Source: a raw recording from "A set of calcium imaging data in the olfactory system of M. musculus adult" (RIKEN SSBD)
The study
Two-photon GCaMP imaging of the living adult mouse olfactory system, from sensory neurons to mitral/tufted cells, comparing activity during nasal airflow (natural breathing, artificial sniffing or continuous flow) and during odors at several dilutions.

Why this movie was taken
It is one of many trials; narrow strips are scanned at about 28 Hz to follow single sniff cycles. The mouse is tracheotomized. GCaMP3 reports calcium in mitral/tufted cells (dendrites in glomeruli, inferred). Odor: ethyl hexanoate 1:100 (inferred from the file label) for 12 s; onset near 55 s is inferred from other trials' signals, so offset would be near 67 s. Artificial sniffing, one cycle per 0.6 s (inferred). Both panels show the same 354 x 24 µm strip, 0.66 µm per displayed pixel. Top: fluorescence, lightly smoothed. Bottom: dF/F against the 48-53 s mean, 4 µm blur: black no change, red +30%, yellow +80%, white +150% or more, blue -25%, cyan -50%. 291 frames, 0.096 s apart, each averaging 3 scans, cover 48.0-75.9 s of an 81 s recording. No motion or bleaching correction; detector offset not subtracted. Nobody chose it for what it shows.

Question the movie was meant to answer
Does calcium signal change around the odor period or with the sniff cycle, and if so where, when and in which direction?

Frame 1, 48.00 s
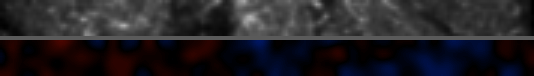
Mitral and tufted cells, the output neurons of the olfactory bulb, are at pre-odor baseline here. Each normally sends an apical dendrite into one glomerulus, where its tuft receives glutamate from sensory axons that share one odorant receptor, while periglomerular and short-axon cells shape that input by inhibition. GCaMP3 reports calcium entering these dendrites during spiking and synaptic drive. In the strip, fine bright-speckled neuropil forms patches roughly 50-110 µm across, probably glomerular tufts. A darker gap with few labelled processes separates two of them, and a thin oblique dark line within the neuropil may be a capillary.

Because the mouse breathes through a tracheal tube, the pump alone draws air through the nose. In other work, airflow itself can drive sensory neurons, partly mechanically, so the bulb may already be paced at 0.6 s per cycle. Ethyl hexanoate, expected near 55 s, should excite some glomeruli and may suppress others through lateral inhibition.

For now calcium lies close to its baseline mean: the neuropil on one side of the gap is slightly above it, and much of the other side slightly below. These weak, patchy differences could reflect sniff phase, spontaneous activity or photon noise; one frame cannot separate them.

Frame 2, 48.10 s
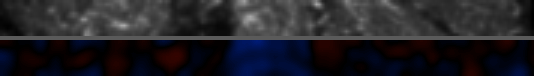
The mitral/tufted dendrites in one patch, the bright neuropil beside the dark gap, now sit together below their baseline calcium. The dip is small, about 6% on average, but it spans roughly 55-60 µm and ends at both edges of the patch. Photon noise should not respect such a border, so this patch is probably a single glomerulus whose tufts share the same sensory input. The neuropil beyond it, slightly low a moment ago, is back to scattered values around its mean, so the strip is not dimming as a whole.

One guess is that this glomerulus follows the pump. The baseline averages several sniffs, so a paced glomerulus would fall below it between inhalation-driven bursts, as calcium is cleared and GCaMP3 releases it. That would be a trough, with no need for active inhibition. A brief spontaneous lull or slight tissue movement could look similar. If sniffing is the cause, this same patch should rise above its mean and dip again about 0.6 s from now.

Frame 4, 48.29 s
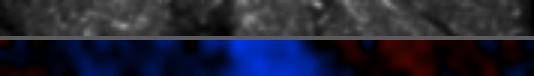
Calcium in the glomerular patch beside the dark gap keeps falling, now to about 17% below its mean. It fell by another 5-6% in each of the last two 0.1 s steps, as expected if its mitral/tufted tufts are getting little drive while calcium is cleared and GCaMP3 unbinds. The decline has run smoothly for about 0.3 s, so photon noise is now unlikely, and a paced trough remains the better guess. It also shows that ongoing activity supplies at least this share of the patch's baseline fluorescence.

Meanwhile the neuropil on the near side of the capillary-like line edges up by only about 2% on average, perhaps 7% at its brightest, while tufts across the gap slip 2-5% below their mean. The dendrites stay in register, so the drop in one patch is neither general dimming nor sideways movement. These side changes are too small to say that neighbouring glomeruli are at different phases of one sniff; lateral inhibition is possible but untested here.

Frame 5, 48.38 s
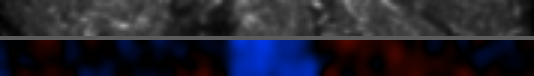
The tufts of the glomerulus beside the dark gap have stopped losing calcium but have not yet been driven again. The patch holds at about 16% below its mean, slightly lower in the half nearest the gap (18%) than in the other half (14%), a difference too small to interpret. A steady drop followed by this levelling suggests that clearance and GCaMP3 unbinding have caught up with the last burst, or that weak new input now balances them. The low calcium still ends at both borders of the patch, about 60 µm apart, supporting one glomerulus sharing one input.

Across the gap, the weak dip has gone within 0.1 s. It could be noise or a faint echo of the same cycle; one dip cannot tell. The neuropil toward the capillary-like line has edged up rather than faded, to about 4% above its mean, still too little to claim a different sniff phase. If the pump paces this trough, recovery should come within the next 0.2-0.3 s.

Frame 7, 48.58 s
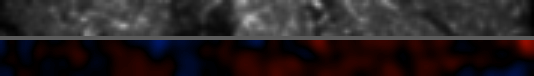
The mitral/tufted dendrites of the glomerulus beside the dark gap are being driven again. Their calcium climbs from about 16% below the mean to 8% below, then 3% above it, all within 0.2 s. The second step is slightly larger, so input is probably still building. The whole patch rises with its processes in register, as expected if its tufts share a burst of sensory glutamate and calcium entry outpaces clearance.

The patch was also near its mean at 48.00 s, so the fall and return took about 0.6 s, matching the inferred pump cycle. That supports sniff pacing, but one cycle cannot exclude a spontaneous lull.

The neuropil toward the capillary-like line stays about 3-5% high throughout instead of reversing, so it is not simply in opposite phase. Across the gap, tufts move by only a few percent, so strong modulation is so far confined to one glomerulus.

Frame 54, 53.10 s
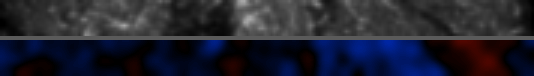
The glomerulus beside the dark gap swings with the pump through this whole pre-odor interval, with no lasting shift in its calcium level. Its mitral/tufted tufts peak near 49.15, 49.8, 50.4, 51.0, 51.6, 52.1 and 52.85 s, so the cycle is 0.6 s. A spontaneous lull can no longer explain that. Probably each artificial inhalation releases a burst of sensory glutamate, and calcium clears between bursts. The bursts are unequal, from about 3% to 20% above the mean with troughs down to about 14% below, so the drive or the tufts' response varies from sniff to sniff. The last cycle goes from 13% below at 52.5 s to 11% above, then back to the mean now.

The neuropil between this glomerulus and the capillary-like line behaves differently. It dips about 10% at 49.5 s, rises 14% at 50.3 s and has now slid to about 9% below, with no clear sniff rhythm, while tissue beyond the line stays within about 6% of its mean. The change stops along the oblique line, so that line probably separates two glomeruli with separate inputs.

Across the gap a faint 0.6 s ripple, only about 3% either way, runs nearly in step with the paced glomerulus, perhaps weak airflow drive or stray light from out of focus.

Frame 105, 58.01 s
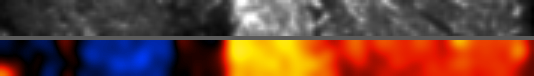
Ethyl hexanoate has recruited the mitral/tufted cells of every glomerulus in the strip, and they have since gone different ways. The tufts across the gap respond first, already about 40% up at 54.83 s. The paced glomerulus follows 0.1 s later, then the tissue beyond the capillary-like line, and the neuropil before it last, near 55.1 s. Such a sequence fits receptors of different affinity, with the most sensitive input reaching threshold earliest in the first odor-laden sniff.

The tufts across the gap peak about 110% above baseline at 55.4 s and then collapse, although odor should still be present. The half nearest the gap, about 55 µm wide, crosses baseline near 56.9 s and sits about 15% below it now; the other half is near baseline. Sensory adaptation, depolarization block of the sensory axons' cells, or feedback inhibition could end a strong burst this way. Pure lateral inhibition is unlikely, since these cells were strongly driven first.

On the capillary side excitation lasts. The paced glomerulus reaches about 120%, its neighbour 105% and the tissue beyond the line 140%, all near 55.8-55.9 s. They still run at roughly 60-90%, 30-65% and 40-80%, each riding up and down with every sniff. The two beyond the paced glomerulus peak about 0.1 s after it, a lag that receptor affinity or local inhibition could set.

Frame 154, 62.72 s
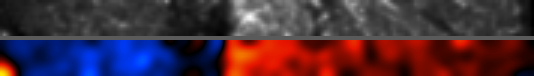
Ethyl hexanoate still excites the mitral/tufted cells on the capillary side of the gap, but more weakly. Over the last sniff, the paced glomerulus runs from about 30% to 65% above baseline, against 60-90% near 58 s. Its neighbour and the tissue beyond the capillary-like line run from about 10% to 30%, against 30-65% and 40-80%. This unequal decline fits adaptation in sensory neurons, presynaptic inhibition of their terminals, or both, and uniform bleaching poorly. In other mice, glomerular habituation after 30 s of odor was mainly peripheral [PMC4585128].

Each sniff still adds calcium on top of the sustained response. The paced glomerulus rises in about 0.2 s, peaks near 62.33 s and decays more slowly, while its neighbours peak 0.1-0.2 s later. The lag repeats over many cycles, averaging about 0.12 s, so the difference in sniff phase is real.

Across the gap, low calcium has spread from about 55 to 85 µm, at roughly 10% below baseline in the far half and 15-20% in the half nearest the gap. A faint 0.6 s ripple of 1-2% rides on it, peaking slightly before the paced glomerulus, so its sensory drive is probably weakened rather than wholly blocked. Sideways drift stays under 1 µm; a small focal shift could still add to the slow decrease.

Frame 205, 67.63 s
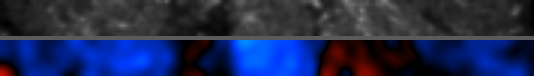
Ethyl hexanoate excitation has ended in the mitral/tufted cells on the capillary side of the gap, consistent with odor offset near 67 s. The paced glomerulus kept cycling at roughly 25-60% above baseline until a last sniff peak at 66.57 s. It is only about 3% above baseline by 67.05 s, then falls, slowing, to about 27% below by 67.6 s. Its tufts dim in place, so calcium clearance fits better than movement.

Calcium here declines for about 1 s with no sniff peak, whereas pre-odor falls lasted about 0.3 s and bottomed near 14-17% below. Sensory neurons still adapted, or lingering inhibition, probably blunt the next airflow-driven bursts. The neuropil between it and the capillary-like line sinks to about 9% below baseline, then jumps to about 5% above at 67.63 s, while the tissue beyond the line stays 11% below. A rise bounded by that line looks like a returning burst in one glomerulus, which makes a stopped pump less likely.

Across the gap, low calcium persists at roughly 12% below in the far half and 20% in the half nearest the gap. During the last seconds of odor, its sniff ripple grew to about 3-4% either way and lifted its tufts to within 0-6% of baseline at 66.47 s, then vanished with the odor. Its sensory input was therefore probably recovering under odor, and the renewed dip fits loss of that drive better than bleaching.

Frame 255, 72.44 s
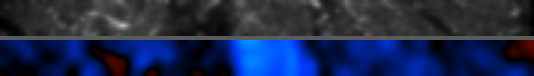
The mitral/tufted tufts of the paced glomerulus stay far below baseline after odor, but their sniff rhythm has not gone. Calcium sinks to about 35% below by 69.4-70 s with almost no modulation. From about 70.3 s small pulses return every 0.5-0.7 s, lifting it to 24-29% below and falling back to 32-34%. Before odor it swung from as low as 17% below to as much as 20% above. So the pump is probably still running, and lasting sensory adaptation or prolonged inhibition is blunting the airflow-driven glutamate; this strip cannot separate them.

The neighbour, up to the capillary-like line, rebounds first. It reaches about 10% above baseline at 67.8 s, then makes smaller peaks near 68.5, 69.1 and 69.65 s, and is about 10% low by 70.5 s. This may be airflow drive, released from inhibition, before it too is damped. Since one glomerulus rose while the other sank, the depth of the paced glomerulus cannot be uniform bleaching.

Across the gap, low calcium lasts until about 71.5 s, at 13% and 20% below in its two halves, and then eases to about 6-7% below. This is a slow recovery, long after odor should have left. A curved process sharpens, and from 72.24 s signal along it rises to about 10% above baseline, possibly dendritic calcium entry or slight refocusing.

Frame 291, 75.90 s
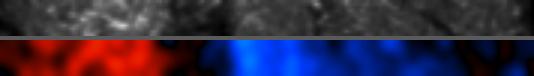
The mitral/tufted tufts across the gap have switched from mild suppression to a clear calcium rise. Averaged over the roughly 100 µm region they cross baseline near 73.5 s, more than 6 s after the inferred odor offset. They climb slowly, with 0.6 s ripples, to about 20-33% above at 75.61 s, and ease to 15-24%. The slow climb may be rebound as inhibition lifts, or recovery of adapted sensory neurons that overshoots. The ripples suggest airflow is driving these tufts again. Their curved process stays in place, but strands around it look brighter, so refocusing may contribute. Bleaching cannot explain the earlier dimming here.

The paced glomerulus is cycling with the pump again, though from a low level. It peaks near 73.2, 73.8, 74.5, 75.0 and 75.6 s, first at about 23-25% below baseline and finally at 15%, falling back to 24-32% between peaks and to 26% now. The pump therefore has not stopped, and the tufts' response to each sniff is partly recovering. The neuropil between it and the capillary-like line stays about 11-17% low, while the tissue beyond the line is nearly back to baseline, so the strip is not brightening as a whole.

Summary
Mitral and tufted tufts pool sensory glutamate within each glomerulus, while local inhibition shapes the input, so neighbours can treat one odor differently. Before odor, one glomerulus about 60 µm wide cycled every 0.6 s, by up to about 17% below and 20% above baseline, probably paced by nasal airflow. Its neighbour, bounded by an oblique dark line, made slower, irregular swings of about 10-14%.

With ethyl hexanoate all parts of the strip were excited within about 0.3 s, tufts across the gap first (54.8 s). Those tufts peaked about 110% above baseline at 55.4 s, returned to baseline by 56.9-57.7 s and then stayed 10-20% below. The paced glomerulus instead kept responding: about 120% at its peak, 60-90% near 58 s and 30-65% at 62.7 s, cycling with each sniff. The neighbour and the tissue beyond the line also kept cycling, more weakly and about 0.12 s later. After odor the paced glomerulus fell to about 35% below baseline, then resumed small sniff pulses from about 70.3 s. Tufts across the gap recovered slowly from about 71.5 s, crossed baseline near 73.5 s and reached 20-33% above it.

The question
Yes, calcium changes both around odor and with the sniff cycle. The direction depends on place and time: excitation everywhere at 54.8-55.2 s, then suppression across the gap and sustained excitation on the capillary side until about 67 s. Next come deep low calcium in the paced glomerulus and a late rise across the gap. Three other trials with the same odor show the same onset order, reversal, after-odor dip and late rise, so this pattern is tied to the stimulus rather than spontaneous.

Sniff modulation is strong in one glomerulus before odor and in all tissue on the capillary side during odor. Across the gap it is faint (about 3%) before odor, fainter early in suppression, and grows to 3-4% in the last seconds of odor. In the paced glomerulus it nearly vanishes after offset, then returns. Without a pump or valve record, pacing and odor times remain inferred. Sideways drift is under 1 µm, but small focal changes and bleaching leave slow decreases less certain than fast increases.

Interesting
1. Burst, long suppression, late rise across the gap. A high-affinity input could adapt or enter depolarization block, or the burst could recruit lasting inhibition; the late rise may be rebound or recovery. The growing sniff ripple suggests input returned partly before odor ended. I am sure of the sequence, which repeats across trials, and unsure of the cause. In other mice, suppressed mitral/tufted responses persisted after GABA-B block [PMC8578712], so postsynaptic inhibition is a candidate. Test with lower odor doses, sensory-axon calcium imaging, blockers of ionotropic GABA receptors and a calcium-insensitive reference dye.

2. Neighbouring regions peaked about 0.12 s apart within the sniff, throughout the odor. Receptor affinity or local inhibition could set this phase. I am fairly sure of the lag, since it holds over about 15 cycles, although frames are 0.096 s apart. Test against pump pressure in the raw 28 Hz scans.

3. After odor the paced glomerulus answered airflow only weakly, while its neighbour briefly rebounded to about 10% above baseline. Sensory adaptation could blunt airflow responses as well as odor responses; glomerular habituation after 30 s of odor was mainly peripheral in other mice [PMC4585128]. I am fairly sure of the weakening and unsure of its cause. Test by logging the pump, recording longer and imaging axons and tufts together.

